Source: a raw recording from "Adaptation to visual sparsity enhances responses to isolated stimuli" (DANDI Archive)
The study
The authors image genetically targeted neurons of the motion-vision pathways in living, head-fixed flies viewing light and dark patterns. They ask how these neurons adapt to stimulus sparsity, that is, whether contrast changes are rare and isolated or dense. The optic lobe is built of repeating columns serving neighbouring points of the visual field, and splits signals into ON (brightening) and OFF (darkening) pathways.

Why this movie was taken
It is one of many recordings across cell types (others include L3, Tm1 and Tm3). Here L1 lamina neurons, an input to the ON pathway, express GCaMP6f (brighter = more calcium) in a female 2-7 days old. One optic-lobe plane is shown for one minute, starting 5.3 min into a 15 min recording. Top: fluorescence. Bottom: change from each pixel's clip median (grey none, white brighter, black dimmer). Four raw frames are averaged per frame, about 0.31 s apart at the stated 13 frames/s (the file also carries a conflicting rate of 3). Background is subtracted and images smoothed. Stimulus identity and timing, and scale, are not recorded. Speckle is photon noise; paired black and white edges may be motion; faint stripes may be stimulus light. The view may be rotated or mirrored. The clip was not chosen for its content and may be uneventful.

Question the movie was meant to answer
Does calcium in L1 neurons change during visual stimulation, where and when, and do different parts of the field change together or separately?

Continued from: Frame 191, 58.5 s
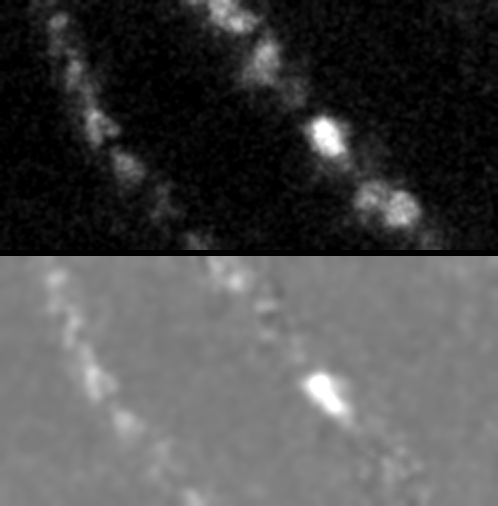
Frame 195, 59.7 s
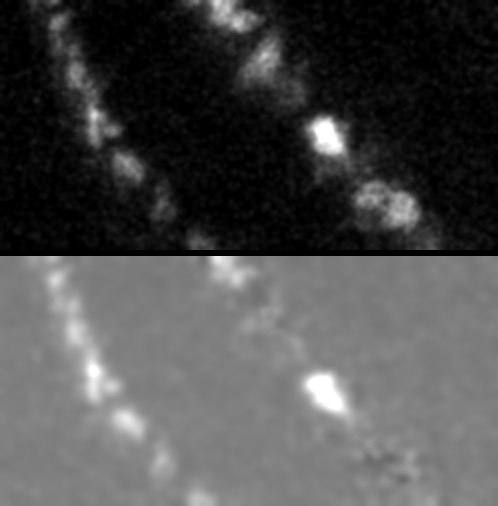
Calcium in the faint row of L1 terminals is again near its highest level at the end of the clip, after another quick swing: about 87% above its earlier level at 58.8 s, 62% at 59.1 s, 84% at 59.4 s and 97% at 59.7 s. The uppermost bright-row terminal follows, at about 30, 23, 30 and 30%. The isolated terminal dips only slightly at 59.1 s and ends at about 50%, its highest, although its centre exceeds the display's range. The pair ends within about 5% of its earlier level.

Over the minute, L1 shows two states. Until 42.2 s both rows vary by small amounts, partly in a slow rhythm linked to movement. From 42.5 s, as the stray-light stripes vanish, the faint row rises by about 70% on average and then fluctuates rapidly together across its columns, while parts of the bright row rise by smaller fractions and more slowly.

A change in the visual stimulus that darkened much of the field, steadily or repeatedly, is the likeliest cause. The shapes and positions of the arbors stay nearly the same, and movement does not increase enough to explain the fluctuations. The stimulus itself was not recorded, so which light changes drove which swings remains unknown.

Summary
L1 neurons carry photoreceptor output into the medulla, one cell per column. In other work, light hyperpolarises them through histamine and lowers terminal calcium, while darkness raises it. The two rows here are probably arbors in layers M1 and M5.

Until 42.2 s calcium stays near its typical level. The bright-row terminals rise and fall together by about 5%, with lows near 9, 19, 28 and 38 s; brief brain shifts accompany the first three, so movement is the likeliest cause. At 42.5 s the faint stray-light stripes present since the start vanish, and within 0.3 s the faint row begins to rise, reaching 60% by 42.8 s and averaging about 70% to the end. It then swings between roughly 35 and 105%, its columns moving together. In the bright row, the isolated terminal rises by about 37% on average and ends near 50%, the uppermost by 18%, the one above the isolated one by 8% and the pair by 1-4%. A calcium response to a changed stimulus is the likeliest explanation. Small movements continue but do not grow enough to explain it.

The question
L1 calcium probably does change with the stimulus. It begins at 42.5-42.8 s, strongest relative to its starting level in the faint row, as the stray light changes. In another L1 fly and an L3 fly of the same dataset, the same stripes accompany lower signal and their absence higher signal; in a further L1 fly they persist while calcium fluctuates, so they mark a screen state rather than set the response. Parts of the field change both together and separately: the faint row's columns fluctuate as a group and share swings with the two upper bright-row terminals (52.3, 57.8 s), the isolated terminal follows a slower course, and the pair hardly changes. Without stimulus records, individual swings cannot be matched to brightening or darkening, and adaptation cannot be assessed.

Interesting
1. The faint row's relative response is much larger than the bright row's. In two other L1 flies the faint row also fluctuated three to five times more than the bright row. Calcium entry may differ between arbors of the same cell, or resting signal may be lower in one layer: in absolute terms the isolated terminal gains more. Confidence is moderate for the difference, low for its cause. Imaging both arbors of single L1 cells during known flashes, with a calcium-insensitive red marker, would test it.

2. The isolated terminal climbs slowly and stays raised for about 17 s while the faint row swings within fractions of a second. Local luminance or slower clearance in that cell could explain it. Confidence is low. Mapping its receptive field while imaging would test it.

3. The bright row's rhythm of about 9 s before the response suggests a recurring movement of the fly or its brain. A weak rhythmic calcium signal is not excluded. Confidence is low. In other work, locomotion changes the gain of lobula plate motion neurons through octopamine (PMC4331282), so behaviour could also alter L1. Filming the fly during imaging in darkness would separate movement from modulation.

